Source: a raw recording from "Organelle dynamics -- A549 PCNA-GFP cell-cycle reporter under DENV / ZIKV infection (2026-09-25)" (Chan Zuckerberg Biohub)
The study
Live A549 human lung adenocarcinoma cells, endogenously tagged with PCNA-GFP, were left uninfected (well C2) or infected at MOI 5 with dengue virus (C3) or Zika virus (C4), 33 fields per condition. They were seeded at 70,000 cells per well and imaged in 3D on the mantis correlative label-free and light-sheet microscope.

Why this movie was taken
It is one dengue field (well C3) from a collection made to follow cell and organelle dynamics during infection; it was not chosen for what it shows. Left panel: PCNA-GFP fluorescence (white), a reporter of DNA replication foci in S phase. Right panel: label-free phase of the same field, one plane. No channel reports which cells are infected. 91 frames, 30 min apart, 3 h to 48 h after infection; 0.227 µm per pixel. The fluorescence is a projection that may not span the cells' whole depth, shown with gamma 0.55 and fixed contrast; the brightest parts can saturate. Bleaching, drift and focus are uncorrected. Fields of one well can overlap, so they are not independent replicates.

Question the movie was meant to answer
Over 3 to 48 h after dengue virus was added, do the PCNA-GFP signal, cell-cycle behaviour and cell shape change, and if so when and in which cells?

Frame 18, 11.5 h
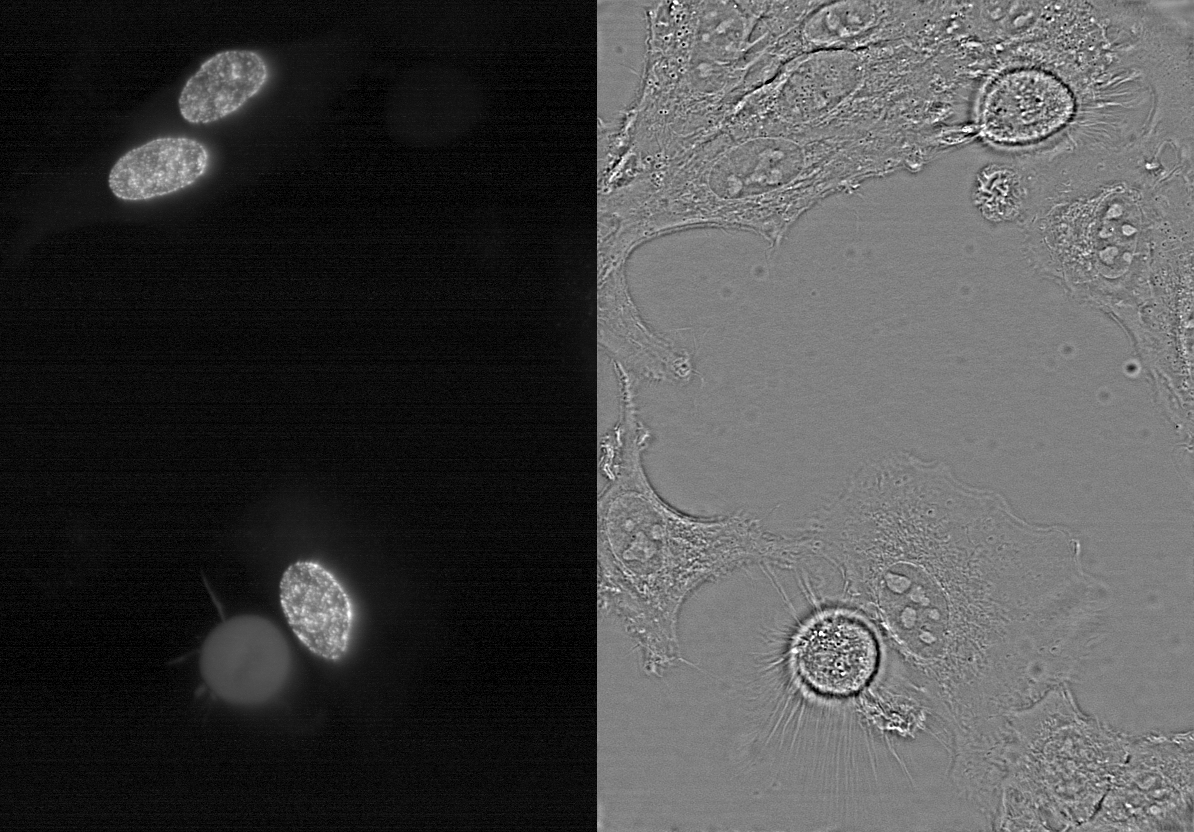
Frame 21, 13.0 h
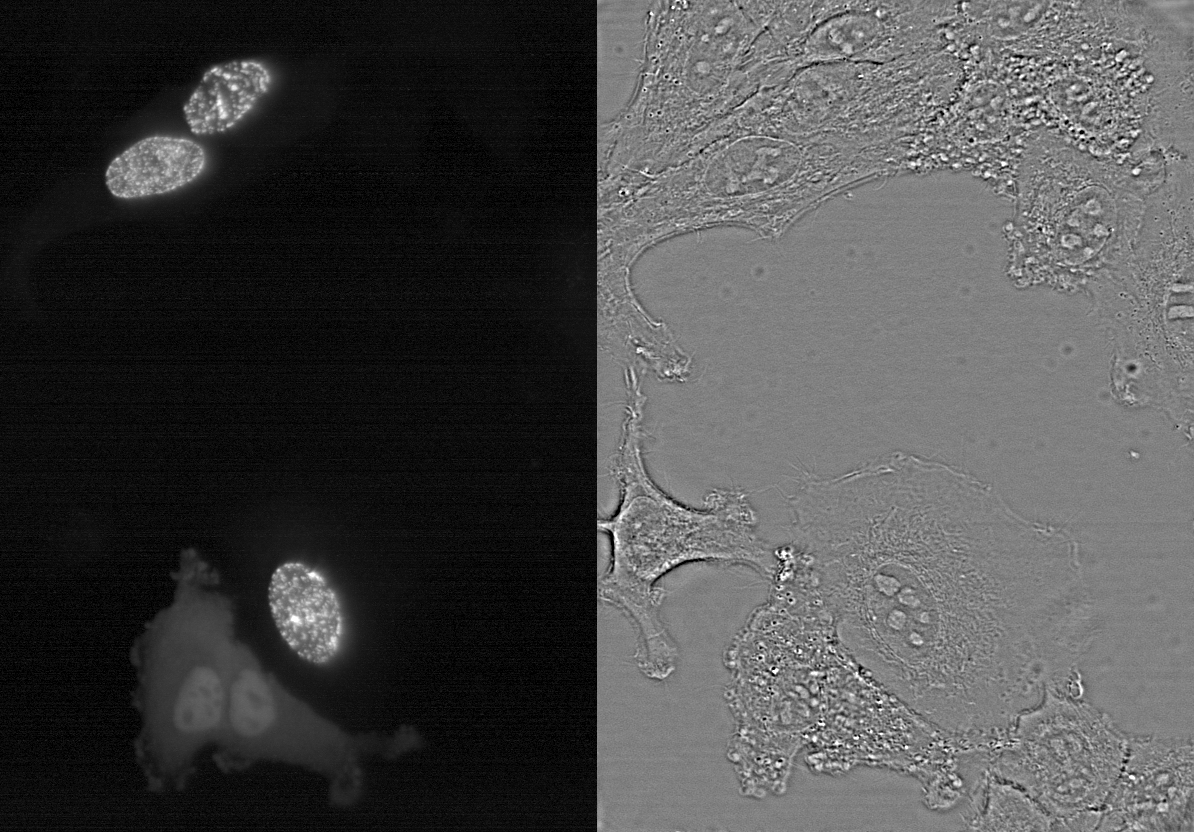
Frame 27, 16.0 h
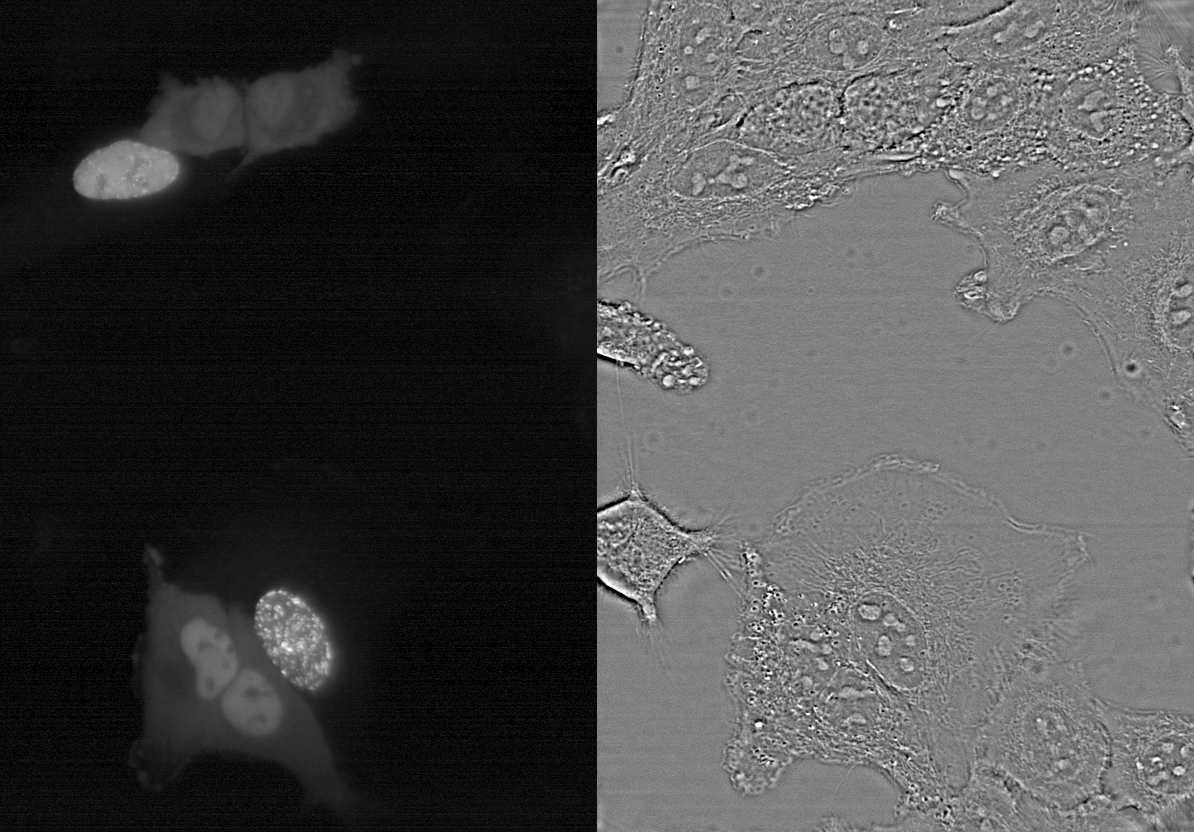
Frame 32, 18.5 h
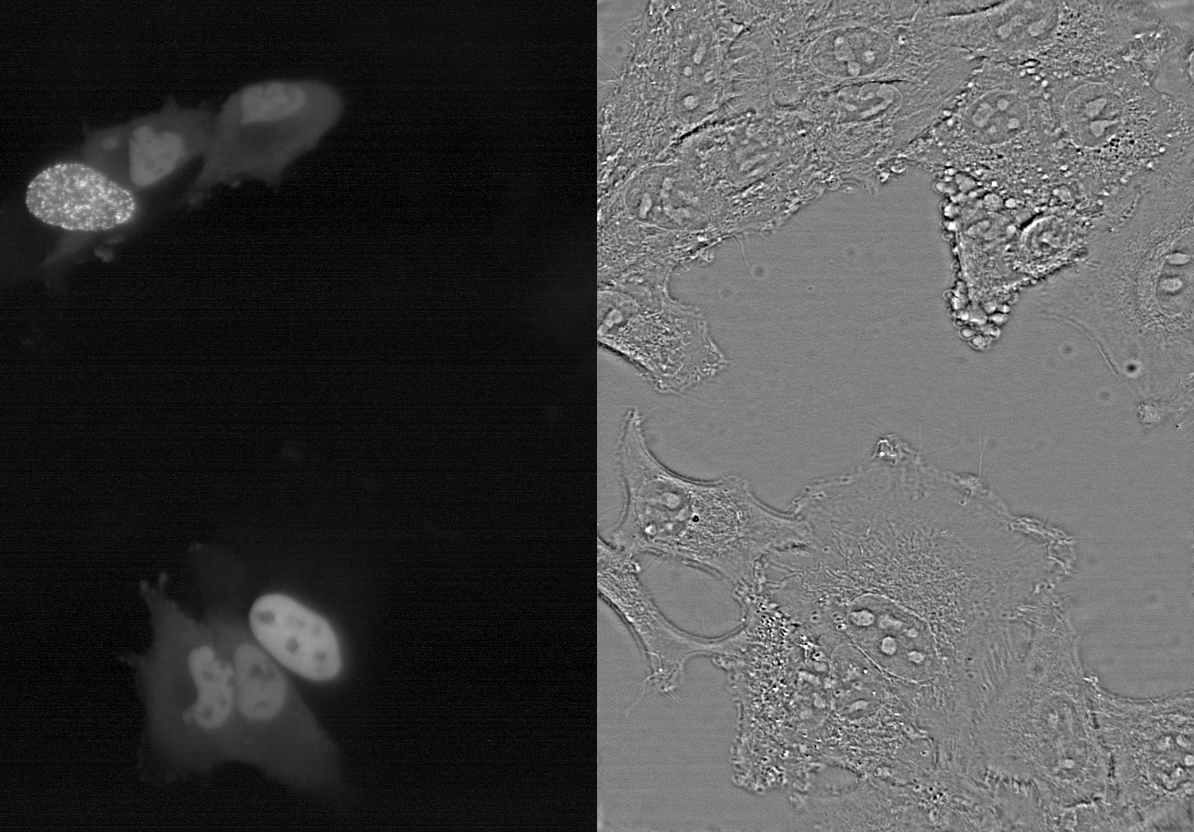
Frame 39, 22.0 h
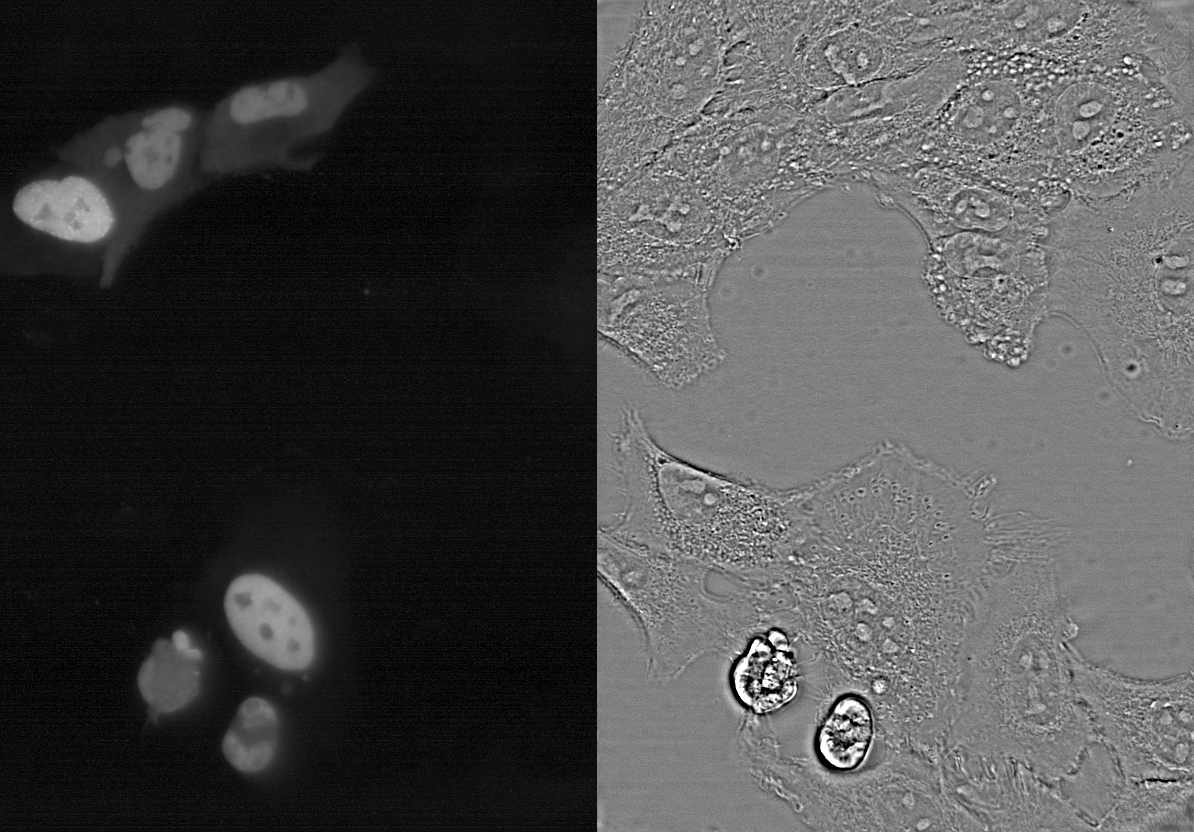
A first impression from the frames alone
Replication foci vanish and return in two nuclei, out of step. Seen: PCNA foci give way to nearly even nuclear PCNA with a few puncta, then many foci return within one 30 min interval (16 h lower, 18.5 h upper). Outlines and nucleoli stay sharp. At 14.5 h the upper nucleus is full of foci while the lower is smooth, and at 16-17 h the reverse holds, so a field-wide focus change does not explain it. Known: loss of foci normally marks the end of S phase, and foci should not return without a division. Inference: clamps were unloaded and reloaded during a reversible replication pause, perhaps from checkpoint signalling or nucleotide shortage under infection stress. The notes report none in eleven uninfected nuclei and one case in another dengue field. Repair synthesis or light damage remain possible.

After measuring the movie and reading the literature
DNA-copying sites vanish, then return hours later
Two of four labelled cells in a dengue-exposed field lost nearly all visible DNA-copying sites for two to four hours and then regained them without dividing, but one of about 21 uninfected cells showed a weaker, shorter version, so the virus cannot be named as the cause.

The control test went against a dengue-specific reading: an uninfected nucleus shows a partial form of the event. Tests of DNA synthesis (EdU), other z-planes and infection status cannot be run on these movies.

PCNA, the sliding clamp of replicating DNA, forms foci in S phase and spreads evenly when S ends. Foci should then stay away until the next cycle. In this field 2 of 4 labelled S-phase nuclei lose and regain them without dividing. The lower one has dense foci at 13.0 h, is almost smooth at 13.5-15.5 h, has foci again at 16.0 h, then shows sparse late-S-like foci and is smooth by 18.0 h. The upper one is nearly smooth at 15-18 h, regains foci at 18.5 h and fades again by 20-21 h, with no clear late-S stage.

Could projection have made this? Unlikely. The two nuclei are in opposite states at the same times, and nucleoli become clearer in the lull. Some measurements are less clean: in the lower lull total GFP falls by up to 17% and rim sharpness drops from 0.125 to 0.100. But sharpness is also 0.100 at 17.5 h when foci are strong. The rise of the free pool is small, and only z-stacks would exclude foci in missed planes.

The best reading is one interrupted S phase, about 0.7. It is stronger for the lower nucleus; a burst of repair is possible in the upper. The nearest paper I opened, PMC11765805, shows hydroxyurea dissolving PCNA foci within minutes and washout restoring them. What remains new is a long event with no added inhibitor; the halt in synthesis here is untested.

One of two other dengue fields has another near-complete case at 39-41 h, with its micronucleus following. In all, 3 of about 20 dengue S-phase tracks have it, against 0 of about 21 uninfected and 0 of 5 Zika. In uninfected C2_0295 a nucleus at the image edge drops from 0.20 to 0.10 at 42.5-43 h, then rises to 0.33 with late-S foci. Counting it, the comparison is 3 of 20 with 1 of 21, one-sided p about 0.28; without it, about 0.11. These are approximate tracks from one well per condition.

Both main-movie cells die hours later, but so do cells that did not pause. Cause is therefore open: dengue about 0.2, with imaging or culture stress and an exaggerated mid-to-late S gap as rivals. Blind scoring of all 99 fields, raw stacks, EdU and a viral stain would decide. The record does not report the event.

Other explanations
A. What the event is.
1. Focus or projection: about 0.05. For: rim sharpness and total GFP drop somewhat in the lower lull; projection may not span the nucleus. Against: opposite neighbours, clearer nucleoli, and equal rim sharpness with strong foci at 17.5 h.
2. S ended, then re-replication: about 0.08. Against: no early-S pattern on return; lower nucleus reaches a late-S pattern within about 1.5 h; no step up in total GFP. DNA content was not measured.
3. S ended, then repair synthesis: about 0.1. Weaker for the lower nucleus (ordered late-S pattern); not excluded for the upper, whose second burst fades in 1-2 h with no clear late-S foci.
Remainder about 0.07: other PCNA relocation without a halt in synthesis.
B. What causes a pause, if it is one (all untested).
4. Exaggerated ordinary gap between mid and late S: about 0.2. For: the uninfected lull and the lower nucleus's lull are followed by late-S foci. Against: most S tracks have none.
5. Imaging or culture stress: about 0.3. For: uninfected partial case. Against: rare and asynchronous.
6. Dengue infection stress: about 0.2. Evidence as above.
Unassigned: about 0.3.

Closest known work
PMC11765805 (opened in part), nearest: live HeLa, PC3 and DU145 cells with PCNA/RPA1 reporters. Same: PCNA foci dissolve, residual PCNA stays in the largest foci, foci return promptly in the same nucleus. Different: imposed by 10 mM hydroxyurea and washout; half-times about 2 min off and 5 min on; HeLa cells then progress and divide. There the free-pool rise is described as considerable; here it is small. What is left as new: the event without an added inhibitor, lasting about 2-4 h, in a few cells of dengue-exposed cultures, and partially in one uninfected cell.
Not opened (abstracts only): PMC6914801 (ATAD5 removes PCNA from stalled forks); PMC7349641 (p21 and PCNA partners); PMC9937006 (coronavirus polymerase, host Pol delta and S-phase arrest); PMC5464964 (endogenous PCNA as cell-cycle reporter). None of these abstracts describes unprovoked reversible loss of foci. Ten searches of openly licensed abstracts cannot show that nobody has reported it.

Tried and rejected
The first automated search found three reversals, all dengue, none in controls; a more sensitive one overturned 'none in controls' with C2_0295 f80-81, confirmed by eye. Flags rejected after viewing: C2_0070 f69 (end of S plus track switch), C2_0295 f29 and several C3_0187 (gradual early-S change), C2_0295 f36 (nucleus entering at border), C4_0257 f43 (dying cell). C2_0070 f11-24: foci weaken, rebound slightly at f14-15 and wane to lasting puncta; cropped, so not counted, but it is a second possible uninfected partial case.
Tracks of 6, 8, 8 (dengue), 7, 14 (uninfected) and 5 (Zika) were returned; I removed two main-movie tracks that are dead debris, giving about 20 dengue. Tracks can fragment, so these are not exact cell counts. Late 'on' states after 24 h in the main movie are apoptotic bodies. The first four frames of the upper track merge two nuclei and are not used. A third uninfected field and two dengue fields were not opened.

